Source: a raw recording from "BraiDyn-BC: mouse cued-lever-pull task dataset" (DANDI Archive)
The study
Water-restricted, head-fixed mice learn over 15 sessions to pull a lever with the right forelimb within 1 s of a tone and hold it for water, while the dorsal cortex is imaged through the intact skull.

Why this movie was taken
It is one excerpt of many sessions, not chosen for its content. Awake female VG1-GC#87 (VGluT1-Cre::Ai162, 107 days), day 11; 56 of 207 trials rewarded that session. GCaMP6s in excitatory neurons reports population calcium, not single cells. Left panel: blue-excited fluorescence. Right: blue minus violet dF/F, brighter = more active, -8.6 to +27.3% against each pixel's 25th percentile in the clip; some vessel signal remains. Olfactory bulbs top, visual cortex bottom, left hemisphere left. 0 to 59.4 s, 199 frames, about 0.3 s each (9 raw frames averaged, so faster changes blur); scale not recorded. Tones: missed 3.9, 13.2, 35.5, 40.4, 45.4, 50.0, 54.5 s; pull too short 23.1 s; success 59.1 s (water 59.3 s). Lever pulls: 7.9-9.4, 14.5, 15.3-15.4, 17.6-17.8, 19.0, 23.3-25.0, 28.1-30.3, 30.6-30.9, 32.2, 59.2 s. Licks occur throughout; body movement (2 s means) is highest at 8-10 and 36-38 s.

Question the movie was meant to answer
How does activity across the dorsal cortex relate, if at all, to tones, lever pulls, licking and body movement?

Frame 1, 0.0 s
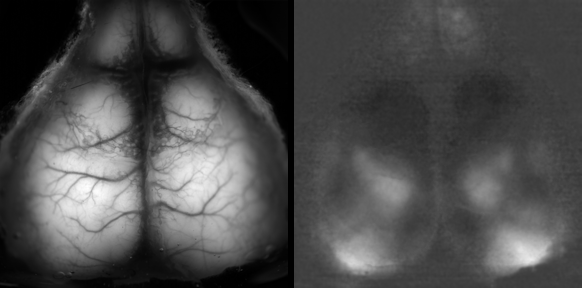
The dorsal cortex of an awake mouse is seen here through intact skull, from frontal motor areas behind the olfactory bulbs, through somatosensory cortex, to visual cortex at the back. Excitatory neurons carry GCaMP6s. When they fire, calcium enters and the indicator brightens, then decays over roughly a second, so each region reports the pooled activity of many cell bodies, dendrites and axons. Violet subtraction removes much of the absorption by blood, though not all. In other work, sound, reaching, licking and whole-body movement each engage overlapping, bilaterally linked networks; the experiment asks which of these this partly trained mouse's cortex follows as tones cue a right-forelimb pull.

No tone or pull has yet occurred, but the cortex is already active and patterned. Calcium is highest in posterolateral visual cortex of both hemispheres, and an oblique patch in each parietal region, probably limb and neighbouring trunk somatosensory cortex, is also raised. Frontal motor cortex is low on both sides. The near mirror symmetry fits coupling through the callosum or shared thalamic and arousal drive, rather than one-sided forelimb control. One frame cannot show whether this pattern is spontaneous, or tied to small movements or licks, and residual haemodynamics may contribute.

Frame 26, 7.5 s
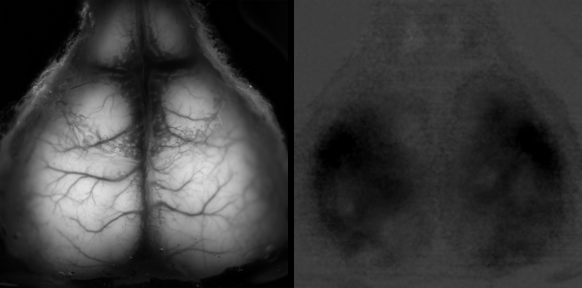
Without any lever pull, the excitatory network swings between regional patterns and nearly cortex-wide rises and falls. The opening visual and parietal activity fades within about a second. By 2.4 s, calcium is raised in both frontal motor areas, along the midline and in lateral, probably whisker, cortex, while parietal limb areas are low. A lick contact follows at 3.0 s, and by 3.3 s much of both hemispheres is active. All this precedes the missed tone at 3.9 s, so the tone cannot have caused it, and activity simply keeps falling through the tone to a deep bilateral trough at 5.1 s. A second, weaker broad rise leads from frontal cortex at 5.7 s and peaks in the parietal patches at 6.3 s, with no lick and little body movement.

The first rise could therefore include preparation for licking and its feedback, whereas the second points to internally generated thalamocortical or arousal drive, or to movements not sensed here, such as whisking. The trough could reflect less firing as calcium clears, with residual blood absorption deepening it. Now, 0.4 s before the first pull, lateral somatosensory cortex is lowest and motor cortex shows no clear preparatory rise.

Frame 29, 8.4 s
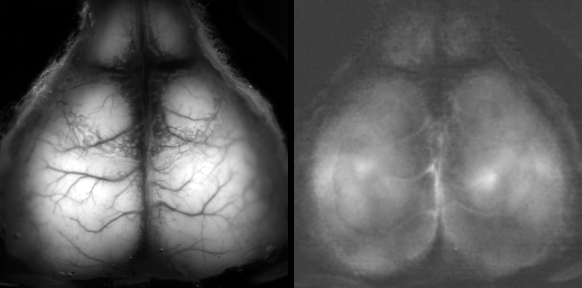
The first lever pull and the first sustained licking begin together and coincide with a shift from frontal activation to a nearly cortex-wide rise. Around 7.8 s, calcium climbs in bands of frontal motor cortex on both sides while posterolateral visual cortex falls. Pull and lick contacts both start at 7.9 s, within about one frame, so averaging cannot separate preparation from movement onset, or arm from tongue. By 8.1 s both hemispheres are raised, and by 8.4 s the parietal patches, probably limb and trunk somatosensory cortex, and lateral somatosensory cortex are strongest.

Frontal excitatory neurons probably carry a motor command or a broader drive to move, with touch, proprioception and arousal then recruiting sensory cortex. The right parietal patch is at least as active as the left, so this is not simply a left-hemisphere response to the right forelimb; licking and high body movement from 8 s fit wider engagement. No tone cued this pull. The bright sagittal sinus and veins warn that residual blood signal adds to the broad rise; the vessels hardly shift, so sideways brain motion is a less likely source.

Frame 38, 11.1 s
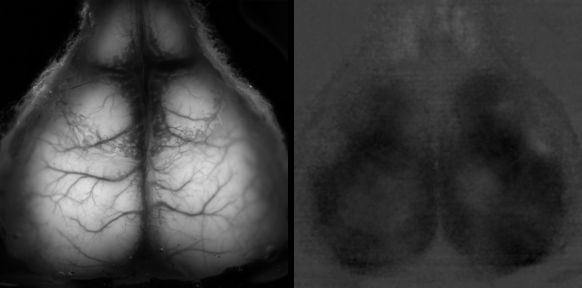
As the lever pull ends, activity leaves frontal motor cortex and concentrates in sensory cortex, then collapses across both hemispheres. From 9.0 to 9.6 s, calcium builds in both parietal patches and stays high in posterior visual cortex while frontal areas fade. Release at 9.4 s does not end the response. By 10.2 s it is weaker but still present, so it follows the high body movement of 8-10 s better than the lever alone; limb and trunk feedback plus arousal probably sustain it, with slow GCaMP6s decay prolonging it. The olfactory bulbs also rise, perhaps through altered sniffing.

Between 10.2 and 10.8 s most of the cortex drops below its reference level, and by 11.1 s the trough is deepest in sensorimotor and lateral cortex, with the right parietal patch relatively spared. Synchronised withdrawal of excitatory drive is likely, but so steep a fall may also include delayed blood absorption. The sinus signal at 8.4 s was brief, whereas the parietal response outlasted it, supporting a neural contribution there.

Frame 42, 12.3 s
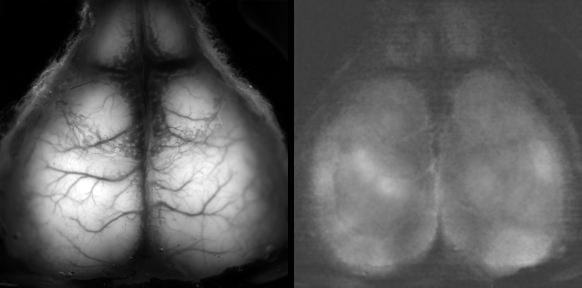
The cortex leaves its trough and enters another broad active state with no tone or lever pull, but with a bout of licking and raised body movement. Recovery is staggered: by 11.4 s calcium returns toward reference in frontomedial motor cortex, more on the left, and in posterior visual cortex, while central sensorimotor and parietal areas stay low through 11.7 s. Both hemispheres then rise together in the frame that includes the first lick contact at 12.1 s, so licking movement, its feedback and arousal are plausible drivers of a rise this fast and symmetrical, with shared thalamocortical drive behind them.

By 12.3 s, as licking continues, the rise has resolved into lateral, probably whisker, cortex and posterolateral visual cortex on both sides, plus two foci along the left parietal band, probably limb and trunk cortex. The left parietal region also brightens in raw fluorescence, supporting a calcium source, while the bright midline sinus marks residual vascular signal, here without any pull. Right-limb movement off the lever could explain the left bias, but the lever record cannot test this. The next tone is 0.9 s away, so it cannot be the cause.

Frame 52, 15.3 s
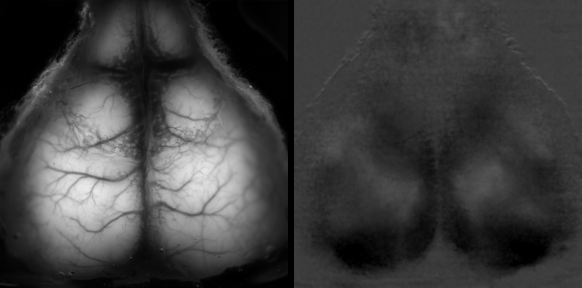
The active state that began before the tone narrows into paired parietal patches, probably hindlimb and trunk somatosensory cortex, then collapses. Both patches are strong by 12.9 s while frontomedial motor cortex falls, so the 13.2 s tone did not start them. Activity broadens again from 13.5 s, just after a lick contact at 13.4 s and while body movement is high. The mouse may have licked to the tone instead of pulling, so this modest rise need not be a response to the sound itself.

By 14.4 s, calcium surrounds a quieter lateral field, probably part of barrel cortex. The pull at 14.5 s, too late to count and without licking, brings no frontal surge like the first; by 14.7 s most areas are fading. The olfactory bulbs stay raised from 12.9 to 14.7 s, perhaps with sniffing.

As the second brief pull begins at 15.3 s, also without a lick, visual cortex is lowest and the parietal patches are relatively spared. Reduced excitatory drive is likely, and delayed blood absorption may deepen the trough. Lever movement alone therefore predicts cortical activity poorly here.

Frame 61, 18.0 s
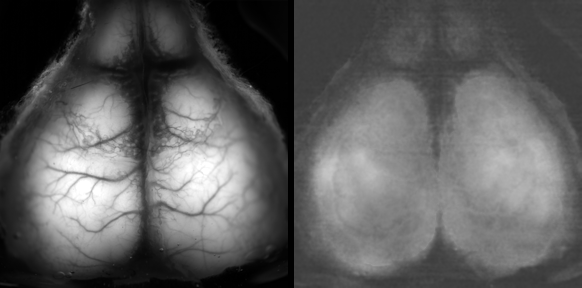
Frontal motor cortex becomes active before an uncued pull and simultaneous licking, and a cortex-wide rise then accompanies the movement. After the brief 15.3 s pull, the paired parietal patches, probably limb and trunk cortex, rebound by 15.6 s, then weaken as lateral and visual cortex sink into a trough at 16.8 s. In the 17.1 s frame, calcium has risen in frontal motor cortex on both sides while parietal limb and visual areas remain low. Pull and lick contacts both start at 17.6 s, so the lead is at least 0.2 s and cannot come from averaging alone.

By 18.0 s, just after release, both hemispheres are raised, most strongly in lateral and parietal somatosensory cortex. Raw fluorescence brightens too, and the midline sinus stays low, unlike at 8.4 s, favouring a calcium source. Frontal neurons probably carry preparation or a drive to move, followed by sensory feedback and arousal. A similar frontal-to-broad sequence at 2.4-3.6 s had no pull but did include a lick, so the frontal lead could prepare licking as easily as pulling.

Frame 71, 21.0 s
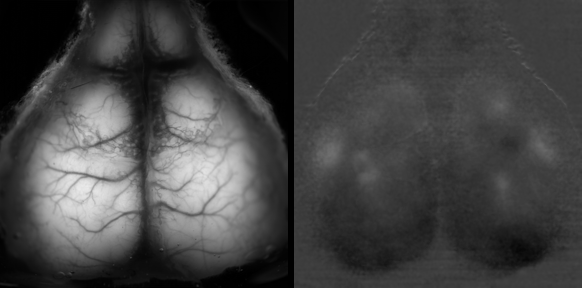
Parietal somatosensory cortex sustains activity on both sides after the broad rise, is boosted by a second brief action, then falls back to its reference level. By 18.6 s, calcium has left most of frontal motor cortex and concentrates in the paired limb and trunk patches, more strongly on the right. This precedes the 19.0 s pull and lick contact, which therefore did not start it, but the patches and posterior visual cortex strengthen from 18.9 to 19.5 s around them. Movement feedback and arousal probably contribute, since body movement is high at 18-20 s; the stronger right side argues against a simple right-forelimb signal. No clear frontal surge precedes this pull, so the lead at 17.1 s is not a consistent preparatory signature.

The olfactory bulbs are raised from 18.6 to 20.1 s, again alongside parietal activity, perhaps with sniffing. By 21.0 s only visual cortex is clearly below reference, while small lateral and parietal foci on both sides, and one in right frontal cortex, remain. Excitatory drive probably fell unevenly; delayed blood absorption may deepen the posterior loss.

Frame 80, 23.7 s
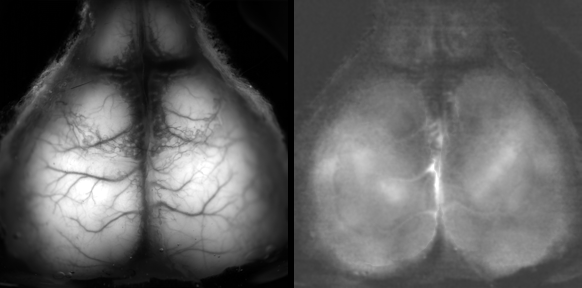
The cortex completes one active cycle before the tone, then rises again across both hemispheres as the mouse makes its first tone-cued pull and licks. By 21.6 s, calcium has recovered in frontomedial motor and lateral, probably whisker, cortex. By 22.2 s, midline retrosplenial cortex has joined, while parietal limb areas lag. No lick or pull accompanies this cycle, and it stays weaker than the rises with licking so far. Frontal activity fades by 22.8 s, leaving visual cortex on both sides and a left lateral focus, so it is unlikely to be sustained preparation for the pull.

After the 23.1 s tone, pull onset at 23.3 s and the first lick at 23.4 s, both hemispheres are raised. By 23.7 s, the parietal patches, probably limb and trunk cortex, stand out while frontomedial cortex is lower. Limb and tongue feedback plus arousal probably drive this, but tone, pull and licking are too close to separate. Left parietal brightening in raw fluorescence supports calcium there; the sinus and draining veins, vivid again as at 8.4 s and without visible brain shift, warn that blood signal inflates the broad rise.

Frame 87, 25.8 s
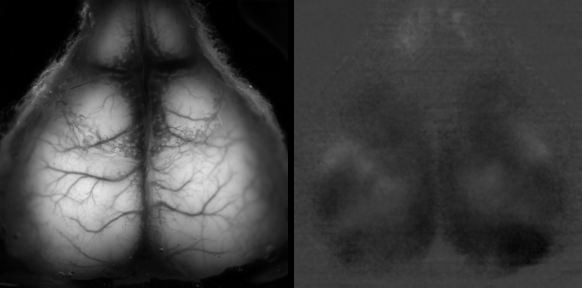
Somatosensory cortex stays active through most of the held pull, then both hemispheres collapse around its release. At 24.0 s calcium peaks in two left parietal foci, probably forelimb in front and hindlimb or trunk behind, and in a matching oblique band on the right. By 24.6 s the right-hand activity has concentrated in the rear patch, and frontal motor cortex has faded although the lever is still held. Holding therefore does not require sustained broad frontal activity; touch and proprioception from both sides, with posture and arousal, probably maintain the sensory response. The sinus and veins fade by 24.3 s while these patches remain bright, so vascular or motion signal mainly affected the onset.

A probable barrel-field area is quieter by 24.3 s, and the olfactory bulbs are raised through 25.5 s, perhaps with sniffing. After release at 25.0 s, the patches weaken steeply between 25.2 and 25.8 s, leaving right visual cortex lowest. Lost limb feedback may contribute, but similar collapses occurred without a release, and blood absorption may deepen this one.

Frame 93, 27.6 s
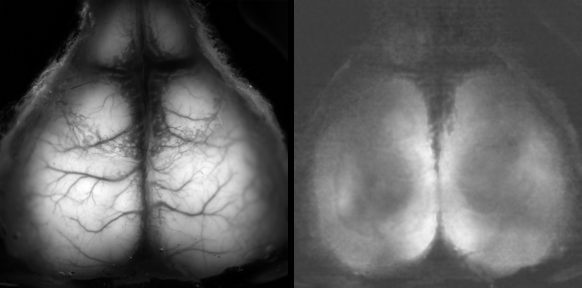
The cortex climbs out of a trough by recruiting a medial network from front to back, with no tone, pull or lick during the rise. By 26.1 s calcium is low across both hemispheres. At 26.4 s it returns in frontal motor cortex on both sides and in lateral, probably whisker, cortex, more strongly on the left, while visual cortex stays deeply depressed through 26.7 s. Activity then extends back along the midline, reaching retrosplenial cortex by 27.0 s. At 27.3 s visual and lateral areas join, and by 27.6 s retrosplenial cortex is brightest while parietal limb areas lag.

Roughly half a second from front to back is too slow for direct axonal conduction alone, so polysynaptic spread or staggered thalamic and arousal drive is more likely. The mouse is almost still: body movement at 26-28 s is as low as anywhere in the clip, so limb feedback is an unlikely driver, and the parietal limb areas lag accordingly. The sinus stays dark beside bright cortex, favouring calcium over blood. The 28.1 s pull is still half a second away, so this could include preparation, but the same frontal-to-retrosplenial order at 21.6-22.2 s faded frontally before a tone-cued pull.

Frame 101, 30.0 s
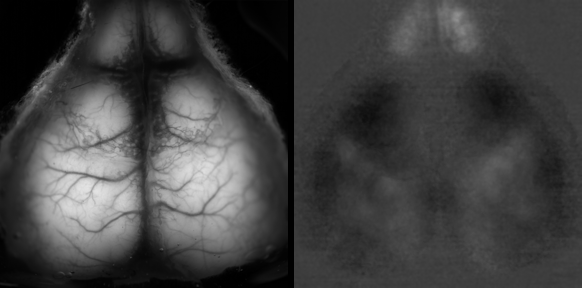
Activity shifts from the medial network to parietal somatosensory cortex as the mouse pulls without a tone and licks, then collapses while the lever is still held. Frontomedial and retrosplenial cortex remain active on both sides at 27.9 s, just before the 28.1 s pull. Activity is broadest at 28.2 s, as licking starts, and the paired limb and trunk patches peak around 29.1 s, after the last lick at 28.7 s, clearly more strongly on the right. Left-limb, trunk or postural feedback plus arousal could explain that bias better than right-forelimb drive or the tongue. The sinus flash at 28.5 s is gone when the patches peak, so they are probably mostly calcium.

By 29.7 s frontolateral cortex is below reference and the patches are fading steeply; by 30.0 s the trough is widespread, although release comes at 30.3 s. Holding therefore does not reliably sustain sensory activity. Adaptation, withdrawn arousal drive or a return to stillness after licking is likelier than lost contact with the lever, perhaps deepened by blood absorption. The olfactory bulbs stay raised, perhaps with sniffing, so the fall is not uniform.

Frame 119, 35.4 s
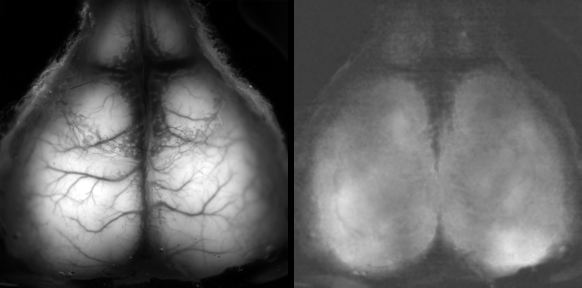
Two brief pulls are each followed by a parietal episode of different size, after which the opposed frontal network takes over. With the 30.6-30.9 s pull and licks at 30.7-30.9 s both hemispheres rise from the trough, though the flashing sinus and a draining vein inflate this. By 31.2 s the paired limb and trunk bands dominate; they outlast the flash, so they are probably mostly calcium, and have almost faded by 32.1 s. After the 32.2 s pull, which has no lick, they recover only weakly, to about half their earlier strength, and fade again by 33.0 s. Limb feedback probably supports both, with licking and arousal enlarging the first.

By 33.6 s central sensorimotor cortex is in a trough. The olfactory bulbs, raised with the parietal bands, fall too, perhaps as sniffing changes. At 34.5 s frontomedial motor, lateral (probably whisker) and posterolateral visual cortex recover while the parietal areas sink deeper, which a uniform blood or arousal change would not explain.

By 35.4 s the whole cortex is active, strongest in left posterolateral and right visual cortex. Licking starts at 35.4 s and the tone sounds at 35.5 s, but the rise was under way by 34.8 s, so neither started it; spontaneous drive or preparation to lick is likelier.

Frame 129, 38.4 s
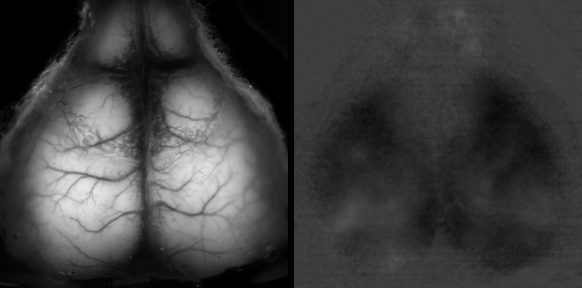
Parietal somatosensory cortex stays active on both sides through the vigorous body movement of 36-38 s, although the lever is never pulled. By 36.0 s the broad rise, which overlapped licking at 35.4-35.6 s, has narrowed to paired oblique bands, probably limb and trunk cortex, with visual cortex still raised, and by 36.3 s frontal motor cortex is near or below reference. Feedback from limbs and trunk, plus arousal, probably sustains the bands, as at 9.0-9.6 s. The sinus shows no flash, favouring calcium. The missed 35.5 s tone could have prompted the movement, but similar episodes arose without tones.

A second lick bout at 37.0-37.2 s brings back lateral somatosensory cortex on both sides and, briefly, frontal cortex, over bands that hardly change, so licking seems to add a broad response to one sustained by body movement. A left anterior focus that may be forelimb cortex stands out at 37.5 s. The olfactory bulbs peak around 36.9 s, possibly with sniffing. Most activity fades by 38.1 s, left visual cortex last, and by 38.4 s frontolateral, retrosplenial and right visual cortex are low. The 2 s movement average cannot show whether movement ended first; delayed blood absorption may deepen the trough.

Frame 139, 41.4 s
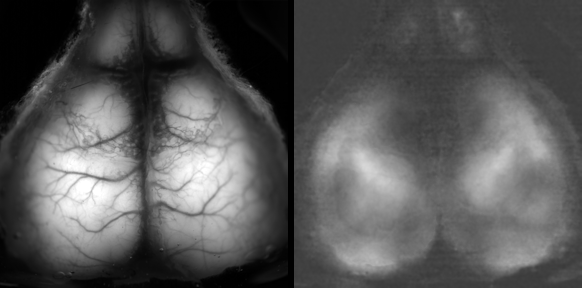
The cortex runs one brief active cycle before the missed 40.4 s tone, then re-engages the parietal network after it, as the mouse licks but does not pull. The trough deepens to 39.0 s, most in frontolateral and visual cortex. By 39.3 s calcium has returned in frontal motor cortex on both sides while visual cortex stays deeply low, and by 39.9 s both hemispheres are active. This repeats the frontal-to-broad order of 26.4-27.6 s with neither pull nor lick and little body movement, so it is probably a recurrent network transition rather than a pull command.

That activity has largely faded by 40.5 s, around the tone. Lick contacts follow at 40.6-40.8 s, and parietal bands, probably limb and trunk cortex, build from 40.8 s; by 41.4 s they are strong with lateral somatosensory and posterior visual cortex, while frontomedial cortex is low. The tone may have prompted the licks, whose movement and arousal then probably drive the rise; a direct auditory contribution cannot be separated. The right band was never fully lost, and body movement continues afterwards. Raw brightening beside a dark sinus favours calcium.

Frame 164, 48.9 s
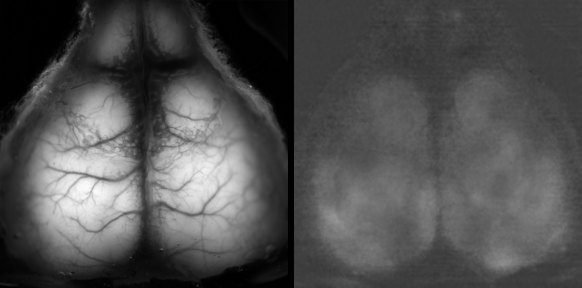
The excitatory network runs another front-led cycle with no lever pull; it starts well before the tone and its peak spans both licking and the tone. Calcium drops first in frontal motor and lateral cortex by 42.6 s, while posterior visual cortex and the fading parietal limb and trunk bands stay raised. By 43.8 s this has reversed: frontal motor cortex recovers as parietal and visual areas sink. A uniform blood or arousal change would not produce such opposed phases; staggered thalamocortical or corticocortical drive probably does.

Midline and visual cortex join by 44.4 s, and by 45.0 s both hemispheres are active, most strongly in posterolateral visual and left lateral cortex, with the sinus dark, favouring calcium. Licking then runs from 45.1 to 45.7 s, and parietal and lateral somatosensory cortex climb to their own peak at 45.6-45.9 s while frontal cortex fades. The missed 45.4 s tone falls inside this and cannot have started it; tongue and body feedback plus arousal are likelier. By 46.5 s activity has narrowed to visual cortex and weaker parietal bands, with raised olfactory bulbs. Frontolateral cortex is lowest at 47.4 s; by 48.9 s frontomedial, left retrosplenial and right visual cortex are only modestly raised, without a lick, so this re-engagement is weak so far.

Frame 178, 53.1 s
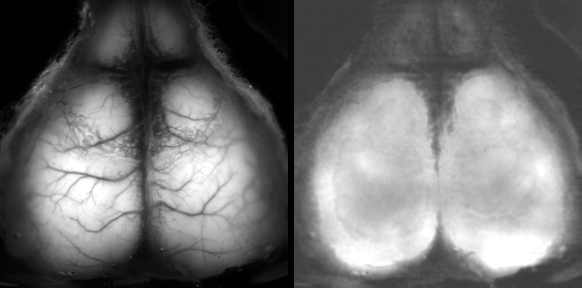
The excitatory network abandons its weak re-engagement, falls silent across both hemispheres, then rebuilds from frontal and lateral cortex into a very strong cortex-wide rise without a lever pull. Faint frontal and parietal foci at 49.5 s have mostly faded by 50.4 s, just after the missed 50.0 s tone, leaving retrosplenial and posterior cortex slightly raised. No lick follows this tone and no surge does either. By 51.0 s calcium is deeply low in frontolateral and visual cortex, while the midline areas are relatively spared.

At 51.6 s frontomedial, retrosplenial and lateral (probably whisker) cortex recover together as parietal and visual areas lag. Focal frontal motor and lateral peaks at 52.5 s could reflect whisking, which is not reported; in an anaesthetised mouse of the same line, whisker stimulation engages similar paired frontomedial and lateral areas while limb cortex stays lower. No lick is sensed until 53.1 s, when the rise is already at its height, so it could prepare licking but not follow from it. By 53.1 s visual cortex is strongest, while parietal limb cortex is last to fill in. The sinus stays darker than the cortex beside it, favouring calcium. The next tone is 1.4 s away, so it cannot be the cause.

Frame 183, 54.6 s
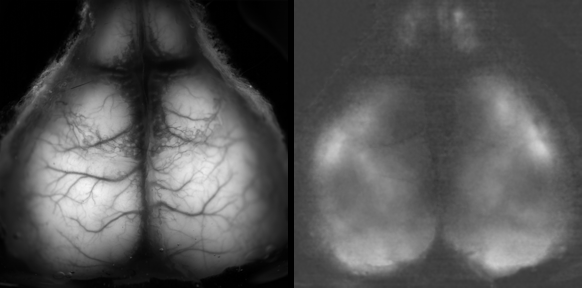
The broad rise gives way to limb cortex, then to anterolateral sensorimotor cortex, again without a lever pull. At 53.4 s, just after a lick contact at 53.1 s, calcium sharpens in the left parietal band, probably forelimb cortex in front and hindlimb or trunk behind, and the right band stands out by 53.7 s as frontomedial motor cortex fades. Right-limb movement off the lever could explain the left lead, but the lever record cannot test this. The sinus stays dark, favouring calcium.

From 54.0 s the limb bands weaken while anterolateral strips emerge on both sides; by 54.6 s these are stronger than the limb bands, especially on the right, with visual cortex and the olfactory bulbs still raised. The strips lie in front of the probable barrel field, which fits mouth and face sensorimotor cortex. No tongue contact is sensed while they build, so jaw or face movement that misses the spout, whisking or sniffing is a more cautious guess than licking itself. They precede the missed 54.5 s tone, which therefore did not start them.

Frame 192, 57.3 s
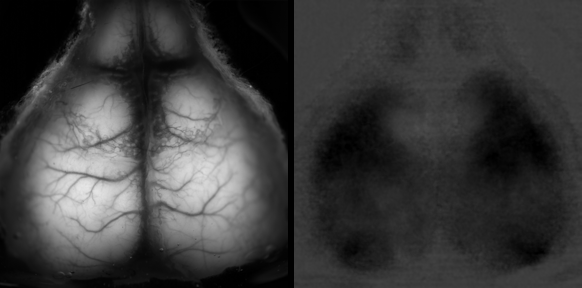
The limb network re-engages after the missed 54.5 s tone, as the mouse licks and moves, then excitatory drive collapses from front to back without a pull. Lick contacts come at 54.8-55.0 s, 0.3 s after the tone, and body movement is high at 54-56 s. By 55.2 s calcium has returned in both parietal patches, probably hindlimb and trunk cortex, with a left anterior focus that may be forelimb cortex. The left parietal patch is stronger at 55.5 s, while frontomedial cortex is low. Raw brightening there beside a dark sinus favours calcium. These bands were weakening before the tone; the tone may have prompted the licking and movement whose feedback revived them, whereas the 50.0 s tone drew no lick and no surge.

The right olfactory bulb peaks at 55.8 s as the patches fade, perhaps with sniffing. Frontolateral cortex is below reference by 56.1 s, while parietal and visual cortex hold out until about 57.0 s. At 57.3 s lateral sensorimotor and posterolateral visual cortex are lowest, with frontomedial cortex relatively spared. The reference is each region's lower quartile, not silence, so calcium clearing toward a quieter state can pass below it; firing probably dropped, with blood absorption perhaps deepening the trough.

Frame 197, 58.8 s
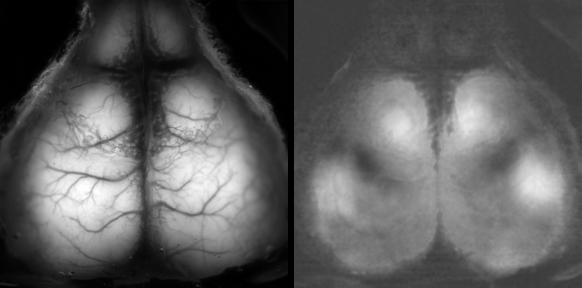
The excitatory network rebuilds from frontal motor and lateral, probably barrel, cortex, and is already in a strong active state just before the tone the mouse will answer successfully. At 57.6 s calcium rises at paired frontomedial foci and a right lateral focus. This start falters at 57.9 s, then recovers by 58.2 s on both sides while visual cortex stays low. Retrosplenial cortex joins by 58.5 s and visual cortex follows, while the parietal limb bands still lag at 58.8 s as the frontal foci and right lateral cortex grow strong.

In other work, whisker motor cortex receives dense input from barrel cortex and its stimulation evokes whisking (PMC5196025), so whisking is a plausible driver, though it is not reported here. No lick has been sensed since 55.0 s and body movement is low, which fits the quiet limb areas. The dark sinus favours calcium. The rise began well before the 59.1 s tone and 59.2 s pull, so neither started it. It could include readiness to respond, but a similar state at 52.5-53.1 s led to a lick and no pull.

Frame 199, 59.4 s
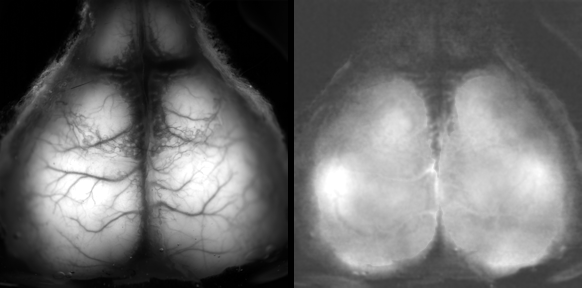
The rewarded pull lands on an already active cortex and turns a patterned frontal-lateral state into activity across both hemispheres. By 59.1 s, around the tone, the left frontomedial focus is still strong, retrosplenial and posterior visual cortex are rising, and the lagging parietal limb bands are filling in. By 59.4 s, after pull onset at 59.2 s and water and the first lick at 59.3 s, the limb areas have joined and the frontal foci are less distinct. Limb and tongue feedback and arousal probably recruit them; tone, movement and reward are too close to separate.

Left lateral, probably barrel, cortex now exceeds the right, reversing the earlier bias. Its position fits whisker input better than right-forelimb drive. The sinus and draining veins flash again, as in several earlier lick bouts, so blood signal inflates the rise.

Across the clip, every lick contact falls on a rising or active cortex, and parietal limb areas follow body movement closely. Pulls without licks (14.5, 15.3, 32.2 s) bring little, and the two missed tones with no lick (3.9, 50.0 s) bring no clear rise. Licking, body movement and the state that precedes them therefore relate to activity better than tone or lever alone, though one excerpt cannot prove cause.

